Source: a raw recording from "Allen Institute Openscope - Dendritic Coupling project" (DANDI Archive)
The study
Awake, head-fixed mice, free to run on a wheel, viewed Gabor-patch sequences and natural movies. After habituation, later sessions violated the learned patterns. The project asks whether coupling between apical dendrites and cell bodies depends on how well visual input matches predictions.

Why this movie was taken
It is one of many recordings, from a session without reversed movies. Male mouse 644972 (Rbp4-Cre;Camk2a-tTA;Ai93, 154 days) expresses GCaMP6f in layer 5 pyramidal neurons of posteromedial visual area (PM); brightening reports calcium rises. Two planes were recorded together: left, nominal 20 µm, aimed at apical dendrites; right, nominal 300 µm, aimed at cell bodies. A bright cell can ghost at the same spot in the other panel. Forward clips: 'worms' 0.8-9.8 s, 'flower' 10.8-19.8 and 20.8-29.8 s, 'worms' 30.8-39.8 s, 'flower' 40.8-49.8 s, with 1 s blanks between. Running speed 0 cm/s throughout. The 50.11 s excerpt has 160 frames, each averaging 3 raw frames (9.5 Hz; about 0.3 s per frame), blurring fast events. Motion-corrected and denoised by the authors; fixed contrast set separately per panel, gamma 0.7; scale not recorded. The excerpt was not chosen for content.

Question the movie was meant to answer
Which structures in each plane change brightness, when relative to the clips and blanks, and do any changes in the two planes coincide?

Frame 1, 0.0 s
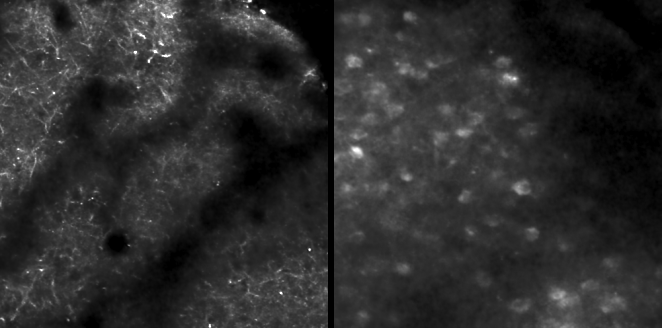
The system is the layer 5 pyramidal neuron of visual area PM, sampled at two points along its length. Each cell body sits deep and sends an apical dendrite toward the pia, where it branches into a tuft. From other work, feedback from higher areas arrives largely on the tuft, while basal and perisomatic dendrites receive more local and feedforward input. Tuft calcium spikes can promote burst firing, and somatic spikes can also invade the tuft. The recording asks how these compartments behave as clips and blanks alternate.

Now, just before the first clip, the mouse is still and the network is at a pre-stimulus baseline. In the superficial plane, GCaMP6f outlines a mesh of fine tuft branches, densest away from large blood vessels, whose dark courses absorb light and probably also dim the deeper tissue. In the deep plane, scattered cell bodies glow faintly. Some look like rings, as expected when the indicator stays out of the nucleus. The smaller spots are probably apical trunks cut across.

One compact soma and a cluster of short superficial processes are already much brighter than their neighbours. They may hold raised calcium or simply more indicator; only change over time can tell. Tufts cannot yet be matched to somata.

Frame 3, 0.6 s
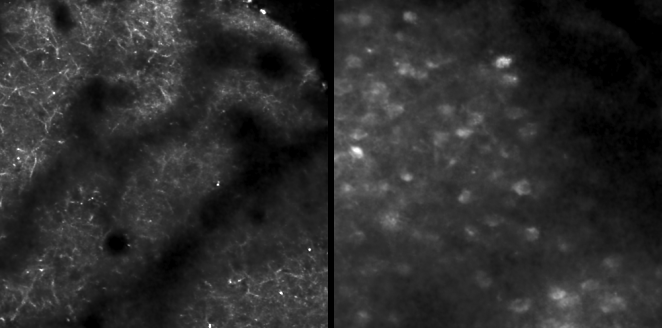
During this blank, individual layer 5 neurons are firing out of step, with calcium falling in some compartments while it rises in others. In the superficial plane, the bright cluster of short processes fades almost to the level of its neighbours, mostly by 0.3 s. So its brightness was raised calcium rather than extra indicator, and we caught the tail of a local dendritic event. A smaller process near the cortical edge fades too.

In the deep plane, one soma dims steadily while the cell beside it brightens over both steps, probably from a new burst of spikes. A fainter, broader soma further away also rises, and two others decline. Falls within a few hundred milliseconds fit GCaMP6f decay after calcium is pumped out. The compact bright soma holds steady, so its calcium state remains unresolved.

The tuft and some somata decline together, but both had begun before the recording, so shared timing does not show they belong to one neuron. Since the clip starts at 0.8 s, it cannot have caused these rises.

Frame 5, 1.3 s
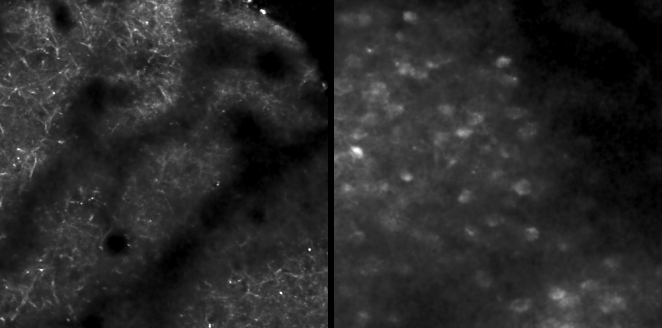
The events that began in the blank are ending, and the layer 5 population shows no selective shared response in the first half second of the 'worms' clip. In the deep plane, the soma that had just brightened fades over both steps, and the dimming cell beside it falls further, leaving mainly a small bright point. The broader, fainter soma also sinks nearly into the background. These smooth declines fit a brief spike burst followed by calcium clearance. They probably continue regardless of the clip, although reduced firing at onset cannot be excluded.

In the superficial plane, an isolated bright spot beside the large vessel also dims, most clearly by 1.3 s. This is probably a branch losing calcium. It overlaps in time with the somatic declines, but at 0.3 s per frame that does not establish coupling. The diffuse fluorescence of both planes also sinks by 6-10%, a broad change that carries no cell-by-cell information and could be weaker summed neuropil activity or a small optical change.

The compact bright soma still holds steady. A single burst would have decayed by now, so strong indicator expression, high resting calcium or sustained firing is more likely.

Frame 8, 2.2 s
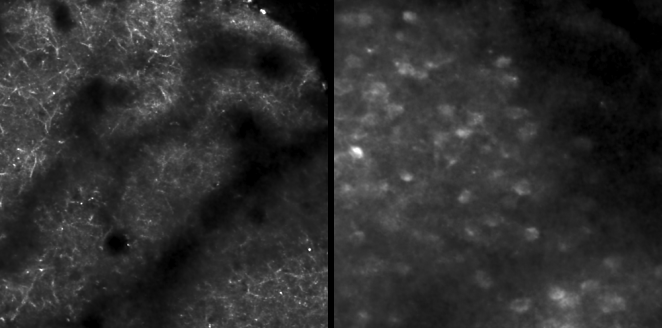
Between the brief events of individual layer 5 cells, the whole neuropil brightens together in both planes about a second into the 'worms' clip. From 1.6 to 2.2 s the diffuse fluorescence climbs by about a tenth, reversing the dip just after clip onset. The gain is largest where there is most indicator and is nearly absent over the vessels, so it scales with the labelled tissue. No branch or soma drops out, the pattern of fine processes and cut trunks is almost unchanged, and the vessel edges stay equally sharp, so a shift in tissue depth is unlikely.

The rise could be weak activity summed over many unresolved dendrites and somata, which would give a diffuse calcium signal in both planes. A small change in blood absorption, collected light or laser power would also scale with expression and reach both planes at once. The movie cannot separate these, so the coincidence is not evidence of dendrite-soma coupling. Nor can one rise be called a response to the clip.

The somata that faded earlier remain low, which fits completed calcium clearance. By 2.2 s the soma with the bright point and a few superficial branches have edged up slightly, too little to call an event. The compact bright soma stays bright.

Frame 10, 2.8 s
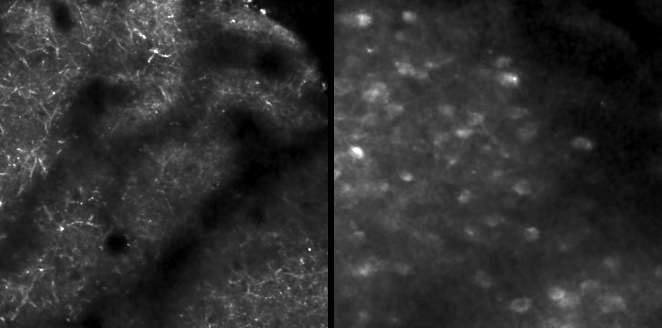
The same tuft cluster and deep soma that were bright together when the recording began now become active together again, the first sign of a repeating dendrite-soma pair. By 2.5 s, about 1.7 s into the 'worms' clip, the cluster of short superficial processes relights, including a forked stretch beside a longer one, and fades slightly by 2.8 s. In the deep plane, the soma carrying a bright point at its edge, probably a dendrite cut across, flares by 2.5 s and is brightest at 2.8 s. Their match at both times makes one neuron plausible, although no trunk is traced.

A second, separate forked stretch of tuft also lights up by 2.5 s and persists at 2.8 s. Whole connected branches rising together suggests a regenerative dendritic event or spikes invading the tuft, rather than input to single spines. Elsewhere in the deep plane, a faint soma at the dim margin climbs over both steps and two others brighten mainly by 2.8 s, probably through continued firing.

Most neighbours show no flare beyond the broad brightening, so this activity is selective. The bright tufts do not overlie the bright somata, which argues against ghosting. One repeat does not show which compartment led, or that the clip drove the event.

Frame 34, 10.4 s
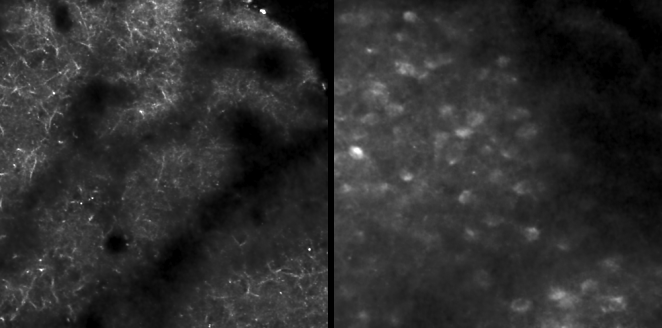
Layer 5 neurons fire in a succession of brief bursts through the rest of the 'worms' clip, and the repeating tuft-soma pair appears again. At 3.8 s, the largest event of this stretch, many tuft branches on both sides of the large vessel flare while several somata brighten, one strongly. A ring-shaped soma flares alone at 6.0 s with only weak nearby tuft signals. At 6.9 s the tuft cluster seen at 0 and 2.5 s lights up once more, again with the soma carrying the bright point. That soma also rose at 4.4-4.7 s, when the cluster brightened only slightly.

Another tuft and soma become strongly active late in the clip. At 8.2 s several separated apical branches gain calcium, including, faintly, a forked one and, more strongly, a straight one across the vessel, while a nearby soma rises only slightly. All flare at 8.5 s and are near baseline by 9.5 s, the tuft first. The soma lies under none of the branches, so it is unlikely to be a ghost. A tuft calcium spike driving a burst, or somatic spikes invading the tuft, would both fit. In other work on V1 layer 5 neurons, nearly all tuft events accompany a somatic one, while about 40% of somatic events fade before the tuft [PMC6974354], which fits strong tuft events with a partner and weaker somatic ones without.

The blank from 9.8 s brings no clear offset response. The compact bright soma persists, with small brief rises near 6.3 and 7.9 s, so it is not wholly static.

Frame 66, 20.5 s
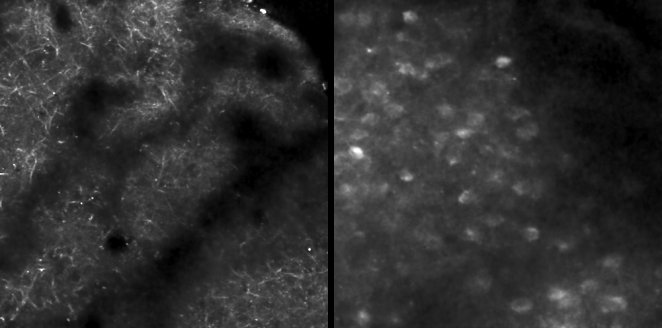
Layer 5 neurons fire one after another through the first 'flower' clip, first with tuft events and then with a run of somatic events that have little tuft counterpart. Tuft branches flare at 11.0-11.3 s, just after clip onset. At 14.2 s other branches flare, among them the straight one across the vessel that lit at 8.5 s; the soma active then stays silent, so that branch probably belongs to another neuron. At 14.5 s a further group of branches flares together with a process at the deep plane's edge, and at 15.1 s a soma with branches nearby.

At 16.7 s a forked tuft branch and a soma off to its side rise in the same frame, the branch fading first. At 17.3 s the repeating tuft cluster lights again with its pointed soma, while a soma near the field edge rises from 17.0 s, stays bright until 18.0 s and drops by 18.3 s.

From 18.3 to 19.5 s the deep plane is very active while few tufts are lit. A soma beside the pointed one rises at 18.6 s, is very bright at 18.9-19.5 s and fades through the blank, and several others flare too. Their tufts may be outside the imaged plane, or their spikes may have failed to reach it, as is common in V1 layer 5 neurons [PMC6974354]. These rises preceded clip offset by up to a second and more, so the offset did not trigger them. The compact bright soma persists.

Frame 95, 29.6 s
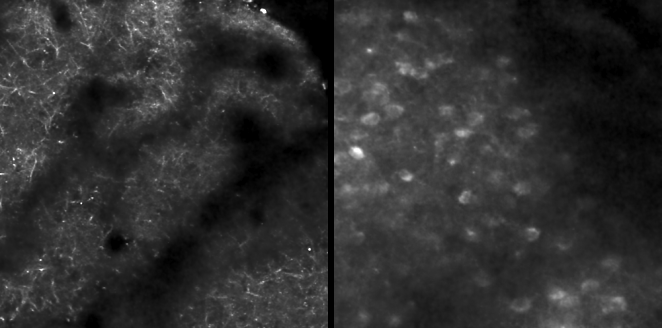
The second 'flower' clip begins with one of its strongest coincident tuft and soma events and then grows quiet. Within 0.3-0.6 s of clip onset, at 21.1-21.4 s, one soma flares in the same frame as several tuft branches, some of them on the near side of the vessel; the branches fade by 22.1 s and the soma more slowly. It is a strong candidate for coupling, but it happened once, and a stimulus-driven response and chance timing remain open. Another soma flares at 22.7 s together with small tuft forks that had also lit with it at 15.1 s, making that pair more convincing.

At 27.1-27.4 s the repeating tuft cluster and its pointed soma rise again, more weakly than before. A second deep point, probably an apical trunk cut across, is faint at 27.1 s, brighter at 27.4 s, flares with a diffuse halo at 27.7 s and has nearly faded by 28.4 s. A superficial branch to one side appears at 27.4 s and peaks at 27.7 s, as do other branches across the vessel. The point lies beneath none of them, so ghosting is unlikely. A backpropagating burst or tuft spike would both fit.

The repeating cluster fired at nearly the same point, about 6.5 s, in the first 'flower', but it also fired during 'worms' and before any clip, so movie content alone does not explain it. Two somata rise faintly by 28.7-29.0 s and a ring-shaped soma by 29.6 s, without an obvious tuft partner. The soma that fired before the blank is back at baseline.

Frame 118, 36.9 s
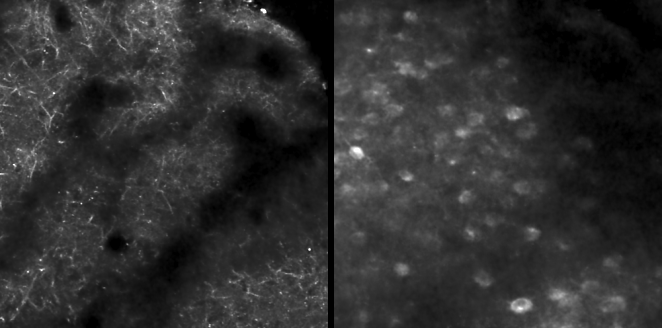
Layer 5 somata and tuft branches fire together repeatedly through the first part of the second 'worms' clip, the busiest stretch so far. At 31.2-31.5 s, shortly after clip onset, a soma flares with tuft branches well away from it, in the same frames, and both fade by about 32.4 s.

A ring-shaped soma then becomes active twice, each time with the same few tuft branches across the large vessel. All flare at 33.4-33.7 s; the tufts fade by 34.0-34.4 s while the soma sinks to a lower plateau. They flare again at 35.9-36.2 s. This soma's event at 6.0 s lit two of those branches weakly, so this is stronger evidence of one neuron than a single coincidence. Other branches lit at 33.7 s had also lit at 3.8 s without it, and probably belong to another cell.

A second soma flares by 35.9 s together with a long forked apical branch and processes beside a vessel. A probable trunk cross-section brightens from 35.3 s, ahead of this peak. The tufts largely fade by 36.6 s while both somata stay raised at 36.9 s. In V1 layer 5 neurons too, calcium signals decay more slowly in somata than in dendrites [PMC6974354]. Bursts invading the tufts or tuft spikes driving bursts would both fit.

A smaller soma rises by 35.3 s and stays raised, probably through continued firing. Most other somata, including the compact one, hold steady, so the activity is selective.

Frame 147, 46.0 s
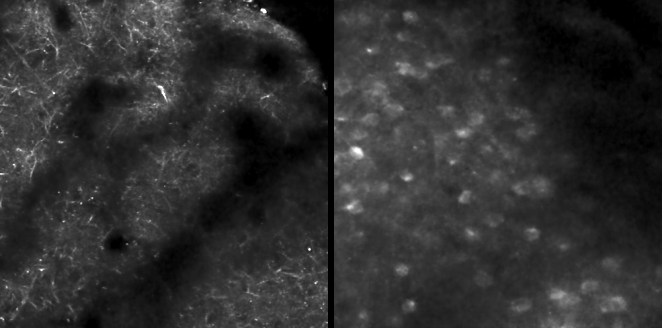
The compact bright soma fires its one large burst late in the second 'worms' clip, showing that it is a living, active neuron and not merely a steady bright label. Beginning at 38.1 s it swells in brightness until its proximal dendrites fill in and stand out, peaks about 38.4-38.8 s, and returns to near its usual level by about 41 s. Over the same frames, long thick tuft branches some distance away, and many others, flare together, one of the largest superficial events of the recording. The branches fade by 39.4 s. Spikes spreading through the cell, or a tuft spike driving a burst, would both fit; one event without a traced trunk cannot join them. A small superficial spot directly above the soma is probably its ghost.

A second soma flares at 38.4-38.8 s and again at 40.0 s, with a small branch near it brightening weakly the first time and strongly the second. The second rise began at 39.7 s, just before clip offset.

Early in the third 'flower', activity is sparse. At 44.1-44.4 s a group of tuft branches and a process at the deep plane's edge flare together, the same branches and process as at 14.5 s and at nearly the same point, 3.6-3.7 s into the clip. A soma flares at 45.4-45.7 s with two small tuft forks that lit with it at 15.1 and 22.7 s. These repeats make both pairs plausible neurons and hint at a content response, but the edge pair was silent at that point in the second 'flower'. A branch beside a vessel brightens alone at 45.7-46.0 s, and a smaller soma active during 'worms' rises again from 45.7 s.

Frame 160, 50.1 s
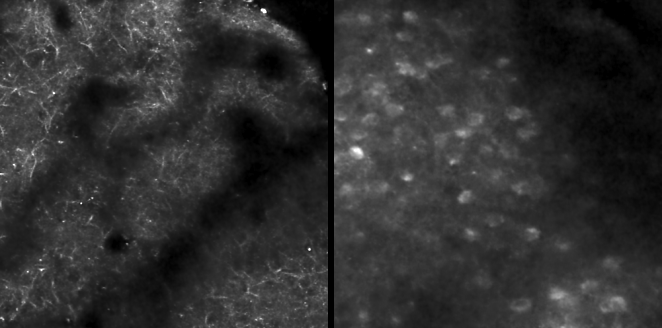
A layer 5 soma and a long forked apical branch become strongly active together late in the third 'flower' clip, and they are the same soma and the same branches that flared together at 35.9 s during 'worms'. All are quiet at 47.6 s. At 47.9 s the branches are already bright while the ring-shaped soma is only partly risen. Both are bright at 48.2 s; the tufts fade first and are gone by 49.2 s, while the soma declines slowly. The tufts' apparent lead may only reflect faster calcium kinetics in thin dendrites. The soma lies near, but not under, a branch beside a vessel, so ghosting is unlikely. Because the pair repeats across two different clips, it is among the best candidates here for a single neuron seen at both ends, though its trunk is untraced.

Tuft flares have now come about 7 s into all three 'flower' clips, but not in the same branches: the cluster active in the first two was silent this time. Flares also came 7-8 s into both 'worms' clips, so this timing is weak evidence for a response to content.

Another soma, raised at 49.2 s, fades without an obvious tuft partner. The first 0.3 s of blank brings no clear offset response. The compact soma is back at its usual bright level after its burst near 38.4 s, so strong indicator expression or high resting calcium probably sets that level, with real firing on top.

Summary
Layer 5 pyramidal neurons of PM carry signals between superficial tufts and deep cell bodies, and GCaMP6f reports calcium from dendritic spikes or somatic firing. In this still mouse, activity was sparse: a few neurons flared briefly at a time, and most returned to baseline within one or two seconds. A diffuse brightness change of roughly a tenth also rose and fell in both planes together; from 1.6 s it was neither a selective response nor a visible depth shift. Several tuft and soma groups fired together more than once. A tuft cluster and a soma with a bright point did so at 0, 2.5-2.8, 6.9, 17.3 and, weakly, 27.4 s; a ring-shaped soma and tuft branches at 33.4 and 35.9 s; a long forked branch and another soma at 35.9 and 48.2 s; branches and an edge process at 14.5 and 44.4 s; and small forks and a soma at 15.1, 22.7 and 45.4 s. The compact bright soma fired one large burst at 38.1-39 s, filling its proximal dendrites, while long tuft branches flared. From 18.3 to 19.5 s several somata were active with few tufts lit. The kymograph crosses two of the deep structures, the pointed soma and the soma active near 36 and 48 s.

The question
Largely. Tuft branches, somata and probable trunk cross-sections change brightness during clips and also in blanks, with clips filling most of the recording. Flares came within about 0.7 s of the onset of three of the five clips, in different neurons each time, so no shared onset response is established, and no offset response appeared. Changes in the two planes do coincide: the amount of active area in tufts and deep plane rises and falls together (correlation 0.68, against 0.21 or less for 95% of time-shifted comparisons), and particular pairs repeat. Offset positions argue against ghosting for these pairs. Without traced trunks they remain candidates. Somatic events with no visible tuft partner do not prove uncoupling: tufts may lie outside the plane, and in V1 about 40% of somatic events fade before the tuft [PMC6974354]. At 0.3 s per frame, the direction of signalling is unresolved. In slices, thick-tufted layer 5 neurons of medial secondary visual cortex rarely fire bursts driven by tuft spikes [PMC7334021], which makes spikes invading the tuft a reasonable first guess. Tuft flares about 7 s into 'flower' involved different branches and also occurred in 'worms', so they do not show content locking.

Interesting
1. One soma and the same long forked branch flared together near 36 s ('worms') and 48 s ('flower'), but a small blip at the soma near 16.7 s left one of its branches dark. Strong bursts may reach the tuft while weak ones fail. The repeat is clear, the mechanism uncertain. Test with sparse labelling and a traced trunk, comparing tuft signal with somatic event size.

2. Two pairs, the edge process and its branches and the soma with small forks, fired at nearly the same points (about 3.6 and 4.3-4.6 s) in the first and third 'flower', but not in the second. This could be a variable response to content or chance. Confidence is low. Test with many repeats, tracking pupil and face movement.

3. Tufts usually faded before somata, with half-decay near 0.3 against 0.5 s. Dendritic signals are also faster in V1 layer 5 neurons [PMC6974354]; thin dendrites may clear calcium faster, or somata may keep firing. The pattern is clear, the mechanism open. Test with faster imaging and electrical recording from the soma.

